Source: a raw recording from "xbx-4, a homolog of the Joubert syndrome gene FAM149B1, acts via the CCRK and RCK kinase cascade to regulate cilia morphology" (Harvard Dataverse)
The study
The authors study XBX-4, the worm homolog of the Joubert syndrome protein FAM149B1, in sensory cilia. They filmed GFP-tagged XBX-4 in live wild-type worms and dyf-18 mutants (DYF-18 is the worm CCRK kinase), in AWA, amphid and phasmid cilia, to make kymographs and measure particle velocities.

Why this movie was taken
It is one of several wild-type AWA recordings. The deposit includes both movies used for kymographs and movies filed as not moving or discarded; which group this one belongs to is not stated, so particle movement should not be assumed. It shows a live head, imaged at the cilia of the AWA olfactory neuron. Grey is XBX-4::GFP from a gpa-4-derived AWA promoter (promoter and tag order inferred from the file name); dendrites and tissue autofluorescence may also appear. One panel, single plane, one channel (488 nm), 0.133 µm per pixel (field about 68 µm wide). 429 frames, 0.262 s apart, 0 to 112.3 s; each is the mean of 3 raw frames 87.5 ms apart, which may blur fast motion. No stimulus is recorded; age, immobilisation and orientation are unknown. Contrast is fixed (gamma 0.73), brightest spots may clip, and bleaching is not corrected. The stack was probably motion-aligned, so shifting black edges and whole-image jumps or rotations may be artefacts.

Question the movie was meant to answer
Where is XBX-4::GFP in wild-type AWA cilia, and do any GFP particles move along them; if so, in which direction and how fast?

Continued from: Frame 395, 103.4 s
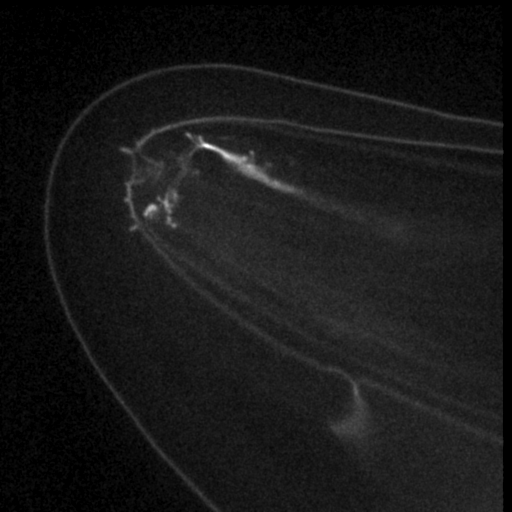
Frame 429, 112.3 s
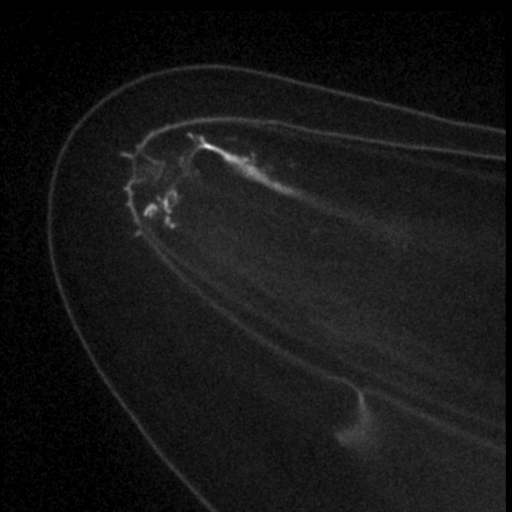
AWA finishes the displacement that began after 101.8 s and then partly returns. By 105.5 s it has retreated a further 0.7 µm and moved 0.7 µm more from the projection-bearing wall, and the bright stretch has turned another 2.4 degrees. The rear of the dendrite then swings back by about a degree, and from about 107.8 s the junction comes forward by roughly 0.8 µm inside a nearly still wall. Another displacement thus ends in partial return, as elastic recoil or slow relaxation of unseen muscle would give.

The stretch brightens by about a sixth until 109 s and then fades, while the dim strand ahead of the junction hardly changes. The far branches show a small open ring and the curled body a hook. Refocusing probably explains these changes, since no front leaves the stretch.

XBX-4::GFP ends where it has been since about 8 s: the bright stretch, twigs and branch tips, with the dendritic swelling fixed. This favours persistent enrichment by binding or balanced exchange. No single IFT-like particle can be followed here, and any forward drift along the stretch is too weak in these 9 s to stand out.

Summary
AWA spreads odour-sensing membrane over a branched cilium at the nose and depends on its dendrite for protein. In other C. elegans cilia, kinesin-2 and dynein-2 carry IFT trains out and back; here XBX-4::GFP showed no single recognisable train. It stayed in a bright stretch with short twigs, the bend ahead of it, and far branches with bright tips.

Apparent redistributions at 6–8 s and 66–74 s, when the rear stretch sharpened as the strand ahead softened, involved no front passing between them, so tilts through focus explain them best. AWA's cilium is known to have only a short stalk before it branches (PMC3965213), so the bend is probably the first branch point and the base probably lies a little behind it.

The neuron kept sliding and swinging inside a nearly still body wall. It was displaced around 0–3, 20–26, 43–47, 72–77, 83–86 and 102–106 s, mostly rearward by 1 to 3 µm but partly sideways, and each time later moved at least part of the way back, probably through weak muscle activity and recoil. By 112.3 s the protein still occupied the same structures.

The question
The movie answers this partly. XBX-4::GFP lies along AWA's twig-bearing process, in the branches and at their tips (0.0, 13.4, 45.1, 81.9 and 112.3 s), and falls off toward the rear dendrite. Without a base marker, I cannot say how much of the bright stretch is cilium.

No single particle could be followed. Using every frame with the neuron's motion removed, weak fluctuations in the bright stretch, a few percent of its brightness, nevertheless drift toward the cilium more than away from it, at roughly 0.5 to 1 µm/s. The bias is clear 4 to 9 µm behind the bend, very weak in the rear dendrite and essentially absent on most lines beside the neuron; no matching rearward flow appears. The strand beyond the bend shows no preferred direction, although frequent outward particles 5% brighter than it should have been detectable. The simplest reading is a mostly held or evenly exchanged pool with a faint forward supply, perhaps in the dendrite ending and not on ciliary IFT. Two other wild-type AWA recordings gave no such bias, so this is tentative and gives no reliable single-particle speed. Saturation, refocusing and the 3-frame averaging could hide faint or fast trains.

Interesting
1. The dendrite carries a faint swelling roughly 28 µm behind the bend, at a distance constant to within about a micron (45.1, 81.9, 112.3 s). It could be a varicosity or a held XBX-4 store. I am fairly confident that it does not travel, but unsure what it is. A cytosolic red marker would separate shape from enrichment, and photobleaching would test exchange.

2. The brightest stretch narrows to a neck just behind the bend and bears twigs farther back. The neck may be the ciliary stalk and the twig-bearing part the periciliary end of the dendrite; in other work, prolonged loss of IFT makes AWA grow branches from that compartment (PMC11593760), but these twigs are in a wild-type animal. Confidence is low; transition-zone and membrane markers with z-stacks would decide.

3. A second smooth outline surrounds the head, and a flared projection leaves the inner outline. The outer outline moves about half as far as the neuron, so it seems mechanically coupled to the head and is less likely to be a fixed fluid edge. Cuticle separating during a moult or a blister is possible, with the projection perhaps cuticle lining a pore. Moulting worms make abrupt rolls that may help loosen old cuticle (PMC4099128); the movements here are far smaller. Confidence is low. Staging, transmitted light and a cuticle-collagen reporter would test this and whether loosened cuticle explains the tissue slip.

